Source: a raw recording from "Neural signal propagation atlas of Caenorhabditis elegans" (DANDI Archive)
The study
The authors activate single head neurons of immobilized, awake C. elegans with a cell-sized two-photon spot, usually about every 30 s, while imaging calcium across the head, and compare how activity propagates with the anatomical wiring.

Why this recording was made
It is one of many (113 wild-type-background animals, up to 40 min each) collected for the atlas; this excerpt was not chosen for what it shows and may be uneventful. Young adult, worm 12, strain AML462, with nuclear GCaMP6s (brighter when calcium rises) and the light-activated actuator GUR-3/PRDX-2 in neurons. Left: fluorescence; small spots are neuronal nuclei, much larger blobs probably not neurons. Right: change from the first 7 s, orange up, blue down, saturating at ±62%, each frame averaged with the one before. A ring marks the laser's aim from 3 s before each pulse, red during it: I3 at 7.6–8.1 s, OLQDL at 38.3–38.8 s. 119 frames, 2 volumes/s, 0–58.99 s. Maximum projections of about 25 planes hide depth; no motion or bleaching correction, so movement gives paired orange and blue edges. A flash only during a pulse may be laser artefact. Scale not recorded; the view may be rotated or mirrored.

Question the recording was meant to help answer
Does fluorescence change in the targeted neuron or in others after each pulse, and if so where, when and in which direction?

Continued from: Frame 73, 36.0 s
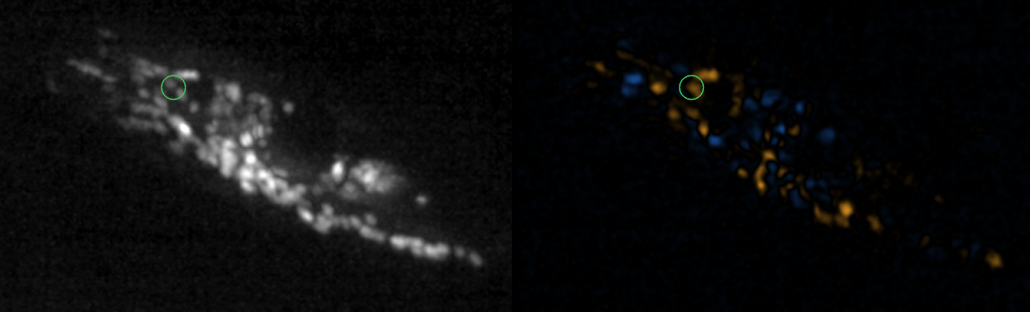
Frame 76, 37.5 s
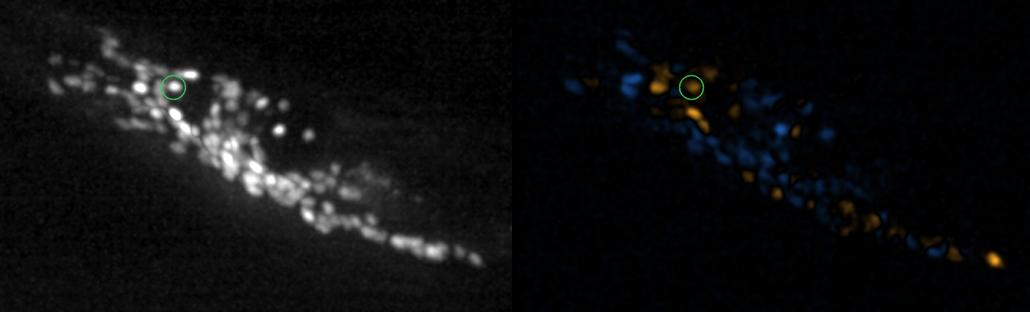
The last trailing neuron jumps just before OLQDL's pulse, from about 50% above baseline at 35.5 s to more than double by 37.5 s. No light has reached OLQDL yet, so the step cannot be its effect, and the nucleus holds its place; spontaneous calcium is the best reading. Some neurons just ahead of it in the file also gain slightly.

OLQDL stays modestly above its early baseline in the last second before its pulse, in displays spanning both scan directions, so its pre-pulse level is steady enough to judge a response against. Its bright, unsplit nucleus at 36.5 and 37.5 s shows no obvious further rise. Two bright neurons just behind it also sit high, and they are stronger at 37.5 s, before any light.

The head settles again after the 36.0 s movement. The isolated neuron nearer the nose is displaced at 36.5 s and back by 37.5 s. Many mid-ganglion neurons drop below baseline together at 37.0 s, more like the depth change at 29.0 s than inhibition. The possible retrovesicular neuron fades to about half above baseline, through falling calcium or the same change in sampled depth.

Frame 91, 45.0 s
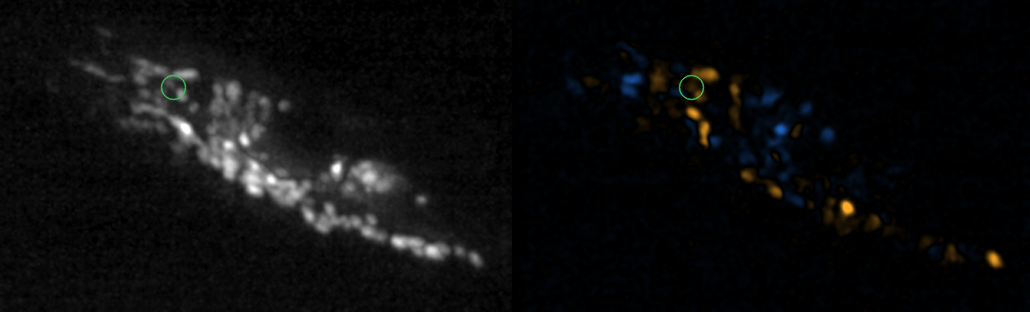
OLQDL shows no clear calcium response to its pulse. Its modest pre-pulse excess continues from 39.0 to 45.0 s without an upward step, and at 42.5 s, in the scan direction that samples it well, its nucleus looks much as at 37.5 s. A small or brief rise could be missed, and the faint field-wide brightening at 38.5 s is stray laser light.

The elongated neuron beside OLQDL looks more raised by 39.0 s, but it only regains the level it has held since about 15 s, after a dip at 37.0 s, so it is not evidence of a follower. The possible retrovesicular neuron climbs from about 60% above baseline at 38.5 s to roughly double by 44.5 s. That climb began by 37.5 s, before the light, and returns it to its level around 30 s, so slow ongoing activity explains it without OLQDL.

The last trailing neuron stays at about twice its baseline, following its step before the pulse. At 43.5 s I3 and the start of the trailing file slide briefly toward the nose; the mixed increases and decreases displayed at 44.0 s largely simplify by 45.0 s, which fits this movement rather than network-wide propagation.

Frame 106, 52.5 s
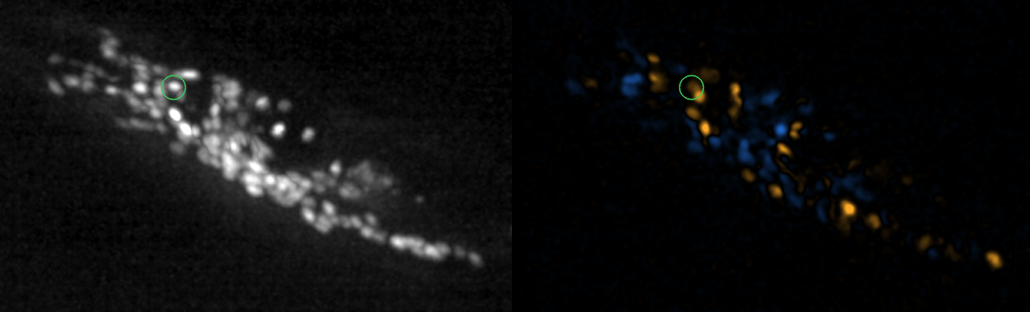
OLQDL still shows no clear response up to 14 s after its pulse. Its nucleus looks much the same at 47.5 and 52.5 s, in the scan direction that samples it well, and its modest excess predates the light.

The possible retrovesicular neuron stays compact and strongly raised throughout, and so does the last trailing neuron. Both persist across scan directions, which favours sustained, probably spontaneous calcium, although slow drift could also maintain them and one trial cannot exclude input from OLQDL. The paired neurons just behind OLQDL dip at 46.0 s, when many neurons dim together, and recover, but they were raised before the pulse.

The elongated neuron beside OLQDL stays raised to 51.0 s, then nears baseline by 52.5 s. This could be calcium clearing, but the isolated neuron nearer the nose gains an increase on its far side at the same time, so renewed displacement may explain it. Its candidacy as a follower weakens. Mid-ganglion decreases persist with little change. They are selective, while the typical nucleus is within a few per cent of its starting level, so bleaching is unlikely. Some began well before the pulse, so lasting displacement or a slow, unevoked calcium fall fits better than evoked inhibition.

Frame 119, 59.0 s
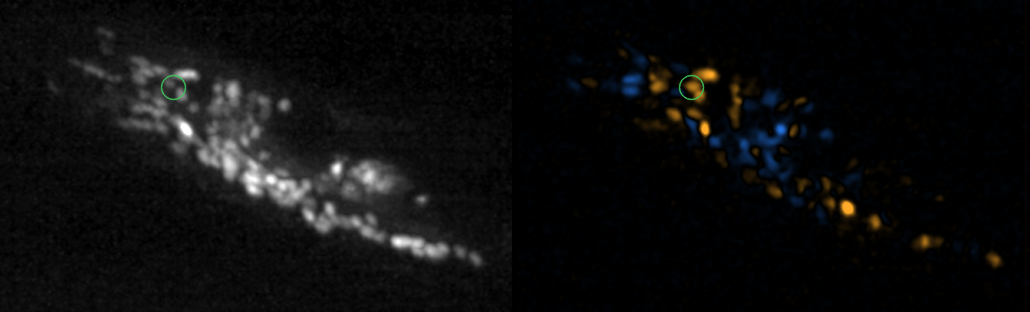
OLQDL shows no prompt calcium response, and its late brightening as the recording ends is hard to assign to its pulse. Its nucleus looks alike at 52.5, 53.5 and 54.5 s, then reads about 60% above baseline from 56.5 to 58.5 s, some 18 to 20 s after the light. A neighbouring anterior neuron brightens with it, and OLQDL had come close to this level at 32.5 s without a pulse, so a local depth change or spontaneous activity is at least as likely. Its faintness at 59.0 s is the alternating depth sampling.

The elongated neuron beside OLQDL is raised again by 53.5 s and mostly stays so to 59.0 s, while the increase at the isolated neuron nearer the nose disappears. The dip at 52.5 s was therefore probably displacement, not calcium clearing.

The possible retrovesicular neuron stays compact and strong, consistent with sustained, probably spontaneous calcium. The last trailing neuron weakens to about 60% above baseline while others earlier in the file rise modestly, so slow activity or drift could explain both. Mid-ganglion decreases persist without a clear new step. They remain selective, so bleaching is unlikely; displacement or a slow calcium fall remains possible. With one pulse per target, OLQDL reveals no convincing follower here.

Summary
Head neurons exchange graded signals through chemical synapses, gap junctions and neuropeptides. GUR-3/PRDX-2 lets light depolarize one neuron while nuclear GCaMP6s reports calcium with a delay. Before any pulse, some anterior neurons were already slightly raised (7.0 s).

After its 7.6–8.1 s pulse, I3 stayed within its ordinary variation. Broad changes at 10.0–10.5 s broke up within half a second. The neuron adjoining I3 then rose slowly from about 16 s, doubled by 22.5–23.5 s and returned to baseline by 32.5 s. The isolated neuron nearer the nose changed and recovered repeatedly (11.5, 13.5, 16.5, 19.5, 21.5, 32.5 s), too fast for nuclear calcium, often while I3 slid toward the nose, so the head was moving locally. Alternate scan directions sampled different depths and mimicked neurons switching on and off.

A possible retrovesicular neuron climbed from about 15 s, doubled by 27.5 s, partly faded around 36.5 s, then stayed strong to 59.0 s. The last trailing neuron climbed slowly and then stepped to about double between 35.5 and 37.5 s, before OLQDL's light. OLQDL, already modestly high, did not clearly change after its 38.3–38.8 s pulse.

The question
The movie answers partly, and weakly. I3 was about a fifth above baseline in one volume (9.5 s), but was nearly as bright before the pulse and at baseline by 10.5 s, so no response is established. OLQDL showed no prompt change in either direction; it brightened by about 60% from 56.5 s, but a neighbour did too and it had nearly reached this level at 32.5 s. By comparison, AWAL in another animal had about doubled some three seconds after the same length of pulse. After I3, the neuron adjoining it is the best candidate, rising with about eight seconds' delay, but the lag and single trial leave spontaneous activity as likely. After OLQDL, the possible retrovesicular neuron rose, but its climb began before the light and first regained an earlier level, and the elongated neuron beside OLQDL only held the level it had kept since about 15 s. Some mid-ganglion decreases began long before that pulse. A missing response does not show a missing connection.

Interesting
1. The neuron adjoining I3 rose and fell over about 16 s while I3 stayed near baseline. It slid with I3 at 19.5 s, so it may also lie on the pharynx. It might be a delayed follower within the pharyngeal network or spontaneously active. Confidence is fairly high that calcium rose, low for its cause. Test with repeated I3 pulses, mock pulses and identified nuclei.

2. The possible retrovesicular neuron and the last trailing neuron held long rises that built up outside the pulses. They might report a slow locomotor or arousal state persisting in an immobilized worm. Confidence is fairly high that at least one reflects calcium, low for its meaning. Test with a calcium-insensitive reference and longer unstimulated recordings.

3. I3 slid toward the nose while the isolated neuron moved the other way and most anterior neurons hardly moved (19.5 s), and similar brief episodes recurred. Pharyngeal contraction could deform tissue locally. Confidence is high for movement, low for its source. Test with fast transmitted-light imaging of the pharynx.

4. Selected mid-ganglion neurons and the farther isolated neuron fell by about 30–60% over the minute, while the typical nucleus stayed within a few per cent of its start. Bleaching is therefore unlikely; lasting displacement or a slow calcium fall in particular neurons remains. Confidence is low between these. The separate dips at 29.0 and 37.0 s were brief and shared by many neurons, as a depth change would produce. Test with reference-corrected tracking.

